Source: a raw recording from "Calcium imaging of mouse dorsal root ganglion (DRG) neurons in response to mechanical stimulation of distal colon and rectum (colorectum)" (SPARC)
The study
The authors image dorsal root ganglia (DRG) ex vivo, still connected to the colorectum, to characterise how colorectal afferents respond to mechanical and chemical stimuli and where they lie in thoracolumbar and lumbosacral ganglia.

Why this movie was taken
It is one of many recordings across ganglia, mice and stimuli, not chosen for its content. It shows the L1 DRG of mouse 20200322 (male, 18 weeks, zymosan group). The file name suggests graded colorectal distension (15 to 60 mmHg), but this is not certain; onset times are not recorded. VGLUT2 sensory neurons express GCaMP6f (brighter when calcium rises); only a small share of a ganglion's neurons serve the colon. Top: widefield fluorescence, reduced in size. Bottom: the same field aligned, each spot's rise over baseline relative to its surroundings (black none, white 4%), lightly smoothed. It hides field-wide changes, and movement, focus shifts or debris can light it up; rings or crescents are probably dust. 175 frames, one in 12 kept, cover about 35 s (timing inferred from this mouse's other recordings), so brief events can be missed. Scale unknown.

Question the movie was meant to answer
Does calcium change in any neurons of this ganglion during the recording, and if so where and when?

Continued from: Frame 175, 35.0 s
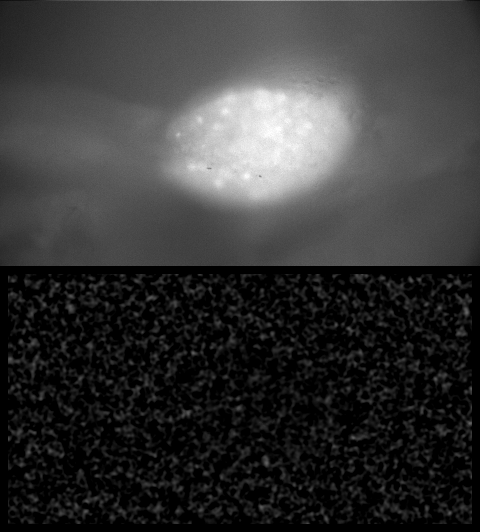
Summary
This L1 ganglion holds sensory cell bodies, a few of which probably serve the colon. Spikes arriving along an axon can open calcium channels in the soma, so GCaMP6f brightens quickly and fades as calcium is cleared. Most VGLUT2 neurons kept their resting glow throughout.

The ganglion was pulled out of place four times, each time farther and for 4.4 to 4.9 s: from about 6.0, 12.2, 18.4 and 24.8 s, by roughly a tenth, a quarter, a half and one soma's width. This matches 5 s distension steps of 15, 30, 45 and 60 mmHg used in earlier work (PMC6513768), and another distension recording of this ganglion shows the same four-step series.

One neuron near the lower margin, beside the right-hand dark speck, rose at every pull. It peaked at 6.4 to 6.6 s and decayed within two seconds, responded more weakly and in packets at 12.3 to 16.5 s, fired in volleys from 18.5 to 22.7 s, and was strongest from 25.1 to 28.4 s, returning to rest by 31.0 s. A small cell between the specks gave brief bursts at about 3.6, 5.8, 7.0, 9.1 and 9.9 s.

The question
Yes, in at least one neuron and probably two. The neuron near the lower margin raises its calcium. The best evidence is 6.0 to 8.6 s, when it rises and decays while the ganglion moves only a tenth of a soma's width; 25.1 to 25.5 s, when it brightens at steady displacement; and 28.4 to 28.8 s, when it falls while the pull holds. In a separate shear-flow recording of this ganglion, a soma at the same place also fires strongly. The cell between the specks probably fires too: its jumps and slower fades occur with little movement. A broader patch beside the first neuron may be a deeper neighbour, and the upper-middle patch, faint from about 11 to 28 s, does not follow displacement but lacks a sharp onset. Small, deep, brief or field-wide changes could be missed. No pressure trace proves that distension caused the firing, or that these neurons serve the colon.

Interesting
1. The main neuron answers all four pulls, including the smallest, and a soma at its position also fires in the shear recording. That resembles muscular-mucosal afferents, which respond to shear and to all four pressures (PMC6513768). I am confident of the timing and moderately sure of distension as the cause; traction on the nerve could also excite it. Synchronised pressure records and controlled tugs on the nerve would decide.

2. Its calcium falls while each pull is still held: within two seconds at the first, and after about three to four seconds at the two largest. The afferent probably adapts, and stronger stretch sustains its firing longer. I am fairly sure of the falls and unsure of the mechanism. Electrical recording of its spikes during held stretch would test this, with zymosan and control mice compared.

3. The cell between the specks is most active in the first eleven seconds, and its bursts ignore most pulls. It may fire spontaneously, which zymosan could promote, or serve another organ. My confidence is moderate, because the signal is small. Longer recordings without stimulation, and silencing the nerve with lidocaine, would test where its spikes begin.

